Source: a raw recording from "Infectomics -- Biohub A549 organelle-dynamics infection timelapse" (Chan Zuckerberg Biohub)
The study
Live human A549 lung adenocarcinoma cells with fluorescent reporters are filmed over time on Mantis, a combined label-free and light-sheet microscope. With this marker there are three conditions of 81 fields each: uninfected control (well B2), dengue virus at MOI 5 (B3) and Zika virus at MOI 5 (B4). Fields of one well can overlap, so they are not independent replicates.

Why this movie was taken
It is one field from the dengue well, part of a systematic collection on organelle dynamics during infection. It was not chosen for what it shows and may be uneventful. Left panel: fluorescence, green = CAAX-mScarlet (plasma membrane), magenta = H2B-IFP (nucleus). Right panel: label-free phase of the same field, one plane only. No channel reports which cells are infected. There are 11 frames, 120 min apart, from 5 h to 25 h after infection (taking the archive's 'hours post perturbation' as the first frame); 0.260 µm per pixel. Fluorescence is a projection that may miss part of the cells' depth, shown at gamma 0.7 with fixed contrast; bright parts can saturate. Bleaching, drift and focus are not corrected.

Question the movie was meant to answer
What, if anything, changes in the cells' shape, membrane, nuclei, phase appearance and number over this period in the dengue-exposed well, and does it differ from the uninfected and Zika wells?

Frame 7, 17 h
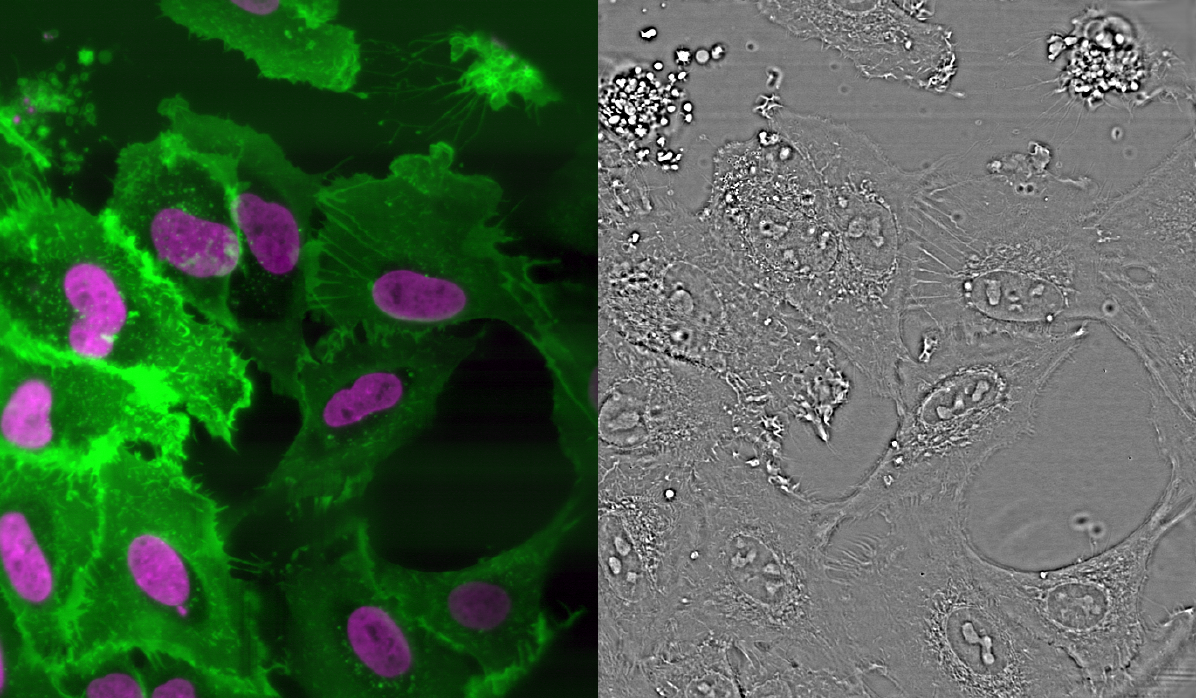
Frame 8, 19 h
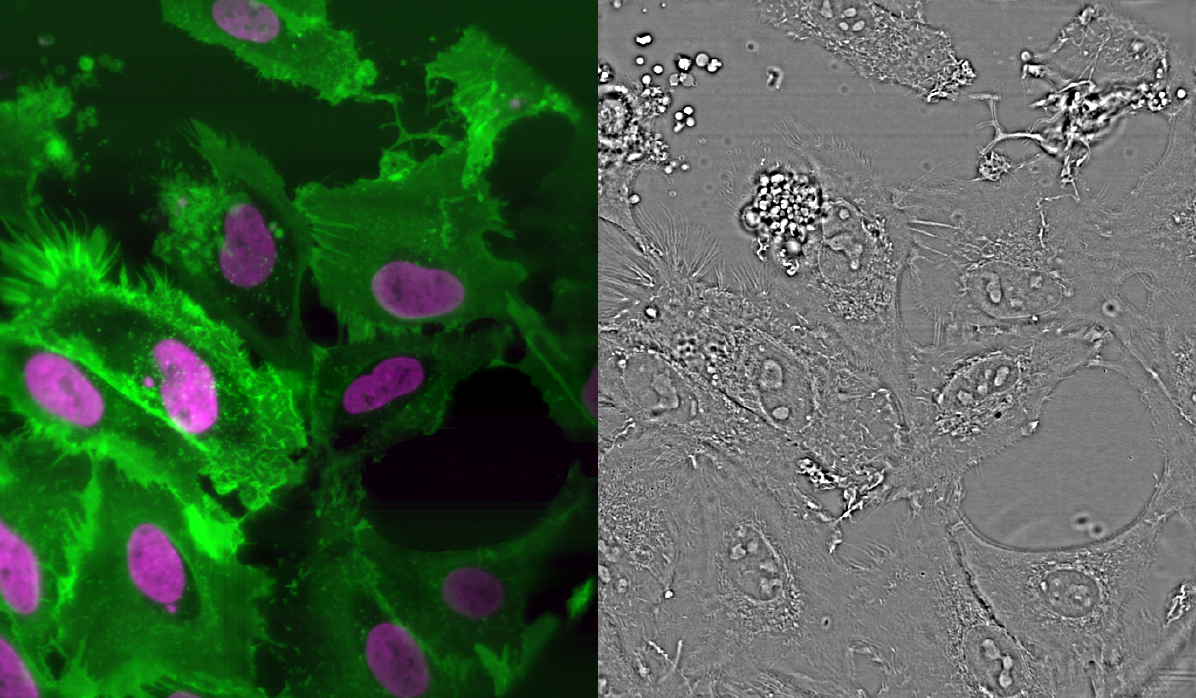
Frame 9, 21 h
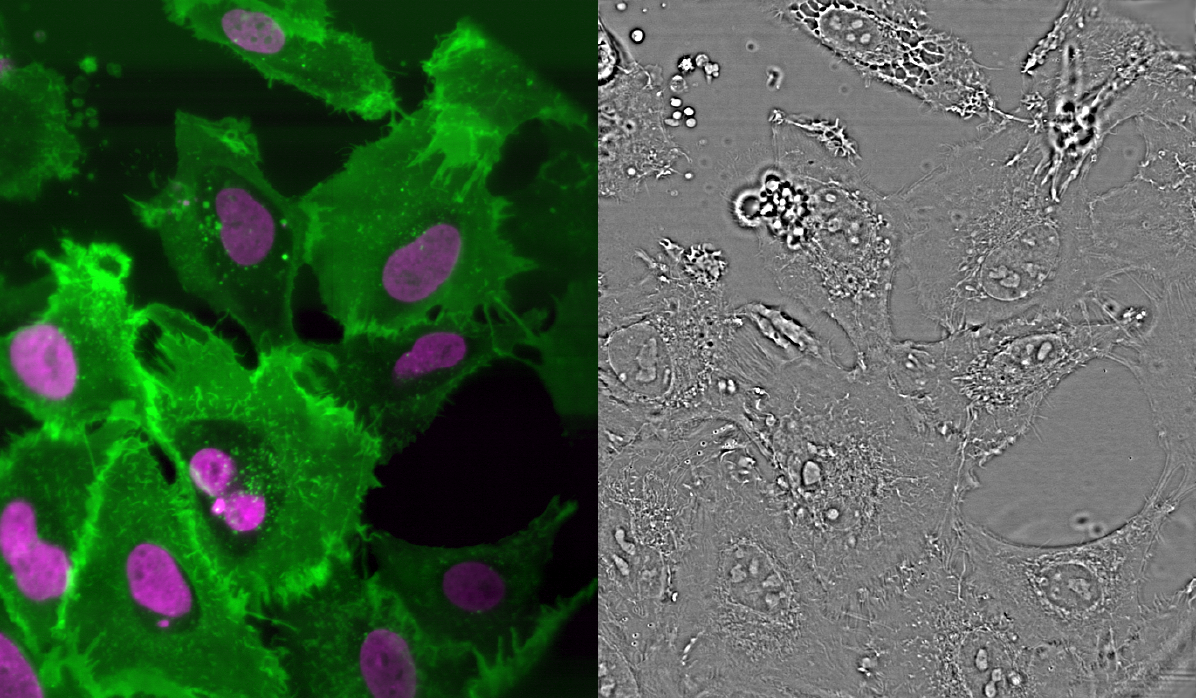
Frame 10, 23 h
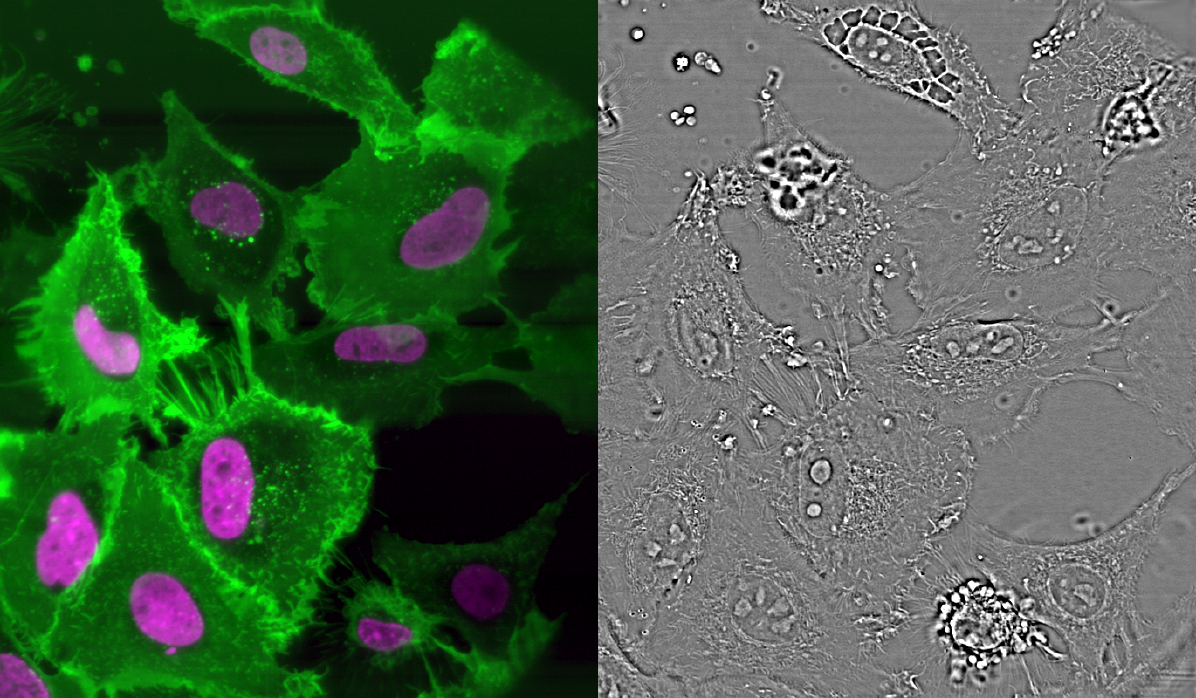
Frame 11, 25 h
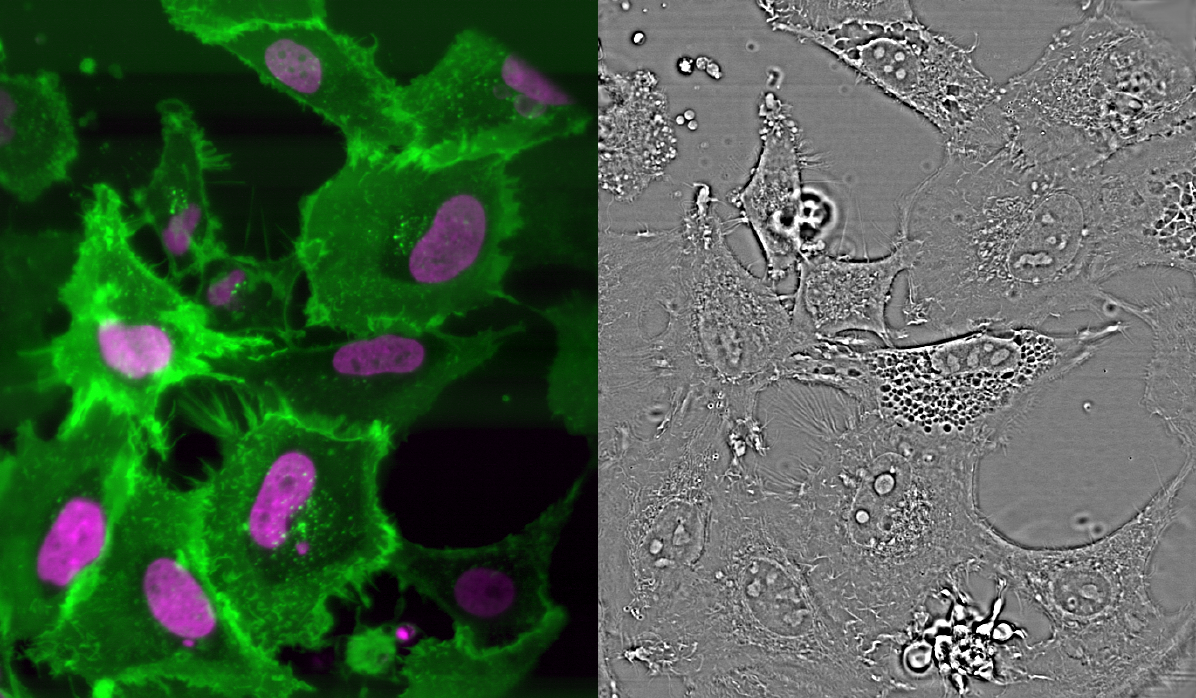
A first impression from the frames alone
Vacuolation begins late and out of step in cells that are not neighbours. No cell is foamy until 21 h. The top cell is then affected first, and by 25 h the spindle-shaped cell and a right-edge cell have filled while the top cell clears. Fine foam in the spindle cell resembles the top cell's earlier stage, so each cell may run the same programme on its own clock. A medium or focus change would be expected to hit all cells together. Infection stage, accumulated light dose or cell-cycle stage could each set the clock (inference). None of the vacuolated cells has collapsed by 25 h, and the four cells that did collapse were not seen to foam first, so vacuolation and blebbing death look like separate outcomes here.

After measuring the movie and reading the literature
Cells turn foamy late, hours apart
In one dengue-exposed field, 3 of about 10-12 lung cells filled with bubble-like compartments, two of them with observed start times about four hours apart; none of five other fields showed this, and the cause was not tested.

Infection of these cells was not tested, nor was the identity of the compartments. The one available check on dengue, recurrence in other dengue fields, came out negative: 0 of 2.

What is seen: 3 of about 10-12 cells in this sparse field become foamy late. The top cell is ordinary at 19 h, holds many bright-walled compartments at 21 h, a rosette of large ones at 23 h and fewer at 25 h. The spindle cell, about 85 µm away, is ordinary at 23 h and packed at 25 h. The third, at the right edge, is foamy at 25 h but too far out of frame earlier to be dated. Asynchrony therefore rests on 2 cells. In the top cell compartment area goes 0.014, 0.051, 0.080, 0.018 over 19-25 h; in the spindle cell phase contrast jumps from 30.9 to 54.7, while the compartment measure only about doubles. Windows were hand-drawn, and cells not called foamy reach 0.022-0.030.

The foam lies in a single phase plane, so projection or averaging did not make it; debris and background argue against drift and focus. The single plane does mean that the top cell's apparent regression could be vacuoles leaving focus.

The compartments carry no H2B in the top cell and no clear CAAX rim, though the spindle ring is marginally brighter than its lumen. Internal-membrane swelling is inferred.

The first reader's interpretation is partly supported. Different start times: yes, in 2 cells. One programme per cell: not shown, as no cell passed through both stages. Foam and blebbing death as separate outcomes: untested. None of 4 collapsing cells was foamy one frame before, but one had isolated vacuoles, and 2 h sampling can hide an onset.

By eye no comparable foam appears in five other fields: 0 of about 39 dengue, 42 uninfected and 24 Zika nuclei. The automatic scan could not confirm this, because blebbing cells score as high as foam. Dengue siblings being as negative as controls leaves local stress and a response to dying neighbours as live rivals.

No paper accompanies the record. The nearest opened result is paraptosis-like vacuolation in Zika-infected myoblasts; for dengue, vacuolated monocytes. What is left as new is the per-cell timing in dengue-exposed A549 cells, from 2 onsets, in nine searches of open abstracts. It is a known kind of change, worth counting across the 243 fields before any cause is claimed.

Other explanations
1. Non-viral stress vacuolation (light, low density, osmotic or nutrient stress, spontaneous macropinosome or lysosome swelling), about 38%. For: confined to the field with fewest nuclei (8, 12, 10 at f1, f6, f11, against 11-24 elsewhere). Against: most cells in the same field stay normal, and other fields imaged on the same schedule show none. Untested.
2. Bystander response to dying neighbours, about 14%. For: the top cell touched the top-right cell that collapsed at 17 h; the right-edge cell lies near its remnant; focal vacuolation round lysed cells is known for a polyomavirus. Against: dengue 003006 has collapsing cells and no such foam; the spindle cell is not beside a corpse. Untested.
3. Focus, drift or reconstruction artefact, about 3%. Against: a check and sharp normal neighbours.
4. Micronuclei: excluded for the top cell, which shows no H2B in the compartments; the uninfected look-alike does.
5. Lipid droplets: unlikely from dark-grey lumens with shared walls; not tested with a dye.
6. Vacuolation as a prelude to blebbing death: not excluded. 0 of 4 collapsing cells showed full foam in the preceding frame, but 1 of 4 had isolated vacuoles at 11-13 h, sampling is every 2 h, and follow-up is 4 h (top) and 0 h (spindle, right edge). The early left and top-left debris were counted as one cell, which is inferred.

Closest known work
Nearest that I opened: PMC7508361 (passages), Zika-infected human myoblasts with caspase-independent, paraptosis-like vacuolation. Same: flavivirus and strong vacuolation. Differs: Zika, muscle cells, infection confirmed, electron microscopy at 48 h. It also cites Monel et al. 2017.
Nearest in virus: PMC8121593 (passages), dengue exposure vacuolates monocytes, 82.5% versus 24.1% in mock at 24 h, linked to TNF-alpha. Differs: blood cells, no released virus detected, fixed stain.
PMC9555206 (passages): Zika vacuoles in neural progenitors, 9-72 h.
PMC6971992 (passages): review; ER-derived vacuoles in Zika-infected cells by time-lapse, ending in paraptosis-like death.
PMC9640912 (passages): live single-cell dengue reporter with ER expansion; no vacuolation in the passages returned.
PMC11581322 (passages): BK polyomavirus, vacuolation in a fraction of cells, transient, focal round lysed cells.
PMC9267113 (passages): drug-induced macropinosome vacuoles in A549, no virus.
Monel et al. 2017 (PMC5470047): tried, not available; known only as cited.
Left as new: only the per-cell timing in live dengue-exposed A549 cells, 2 dated onsets, with infection unconfirmed.

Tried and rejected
Field-wide scan for dense closed dark compartments: main f9, f10, f11 give 0.193, 0.273, 0.194 (top cell, top cell, right-edge cell), but a collapsed cell in 008002 f11 gives 0.219 and a blebbing cell in 003006 f10 gives 0.178, and uninfected 006008 reaches 0.158 at f8 on micronuclei. The ranges overlap, so the scan does not separate foam from other textures, and the spindle cell is never its top hit; absence elsewhere rests on the eye. Uninfected perinuclear 'vacuoles' were rejected as H2B-positive micronuclei. Small droplet-like dots in a dengue 003006 cell at 5-13 h were judged a different texture by eye, not by measurement. Nuclear counts are Otsu components and merge touching nuclei. Folder 'other8' was on disk but not opened through the tool and was not used. No statistical test: one well per condition, possibly overlapping fields.

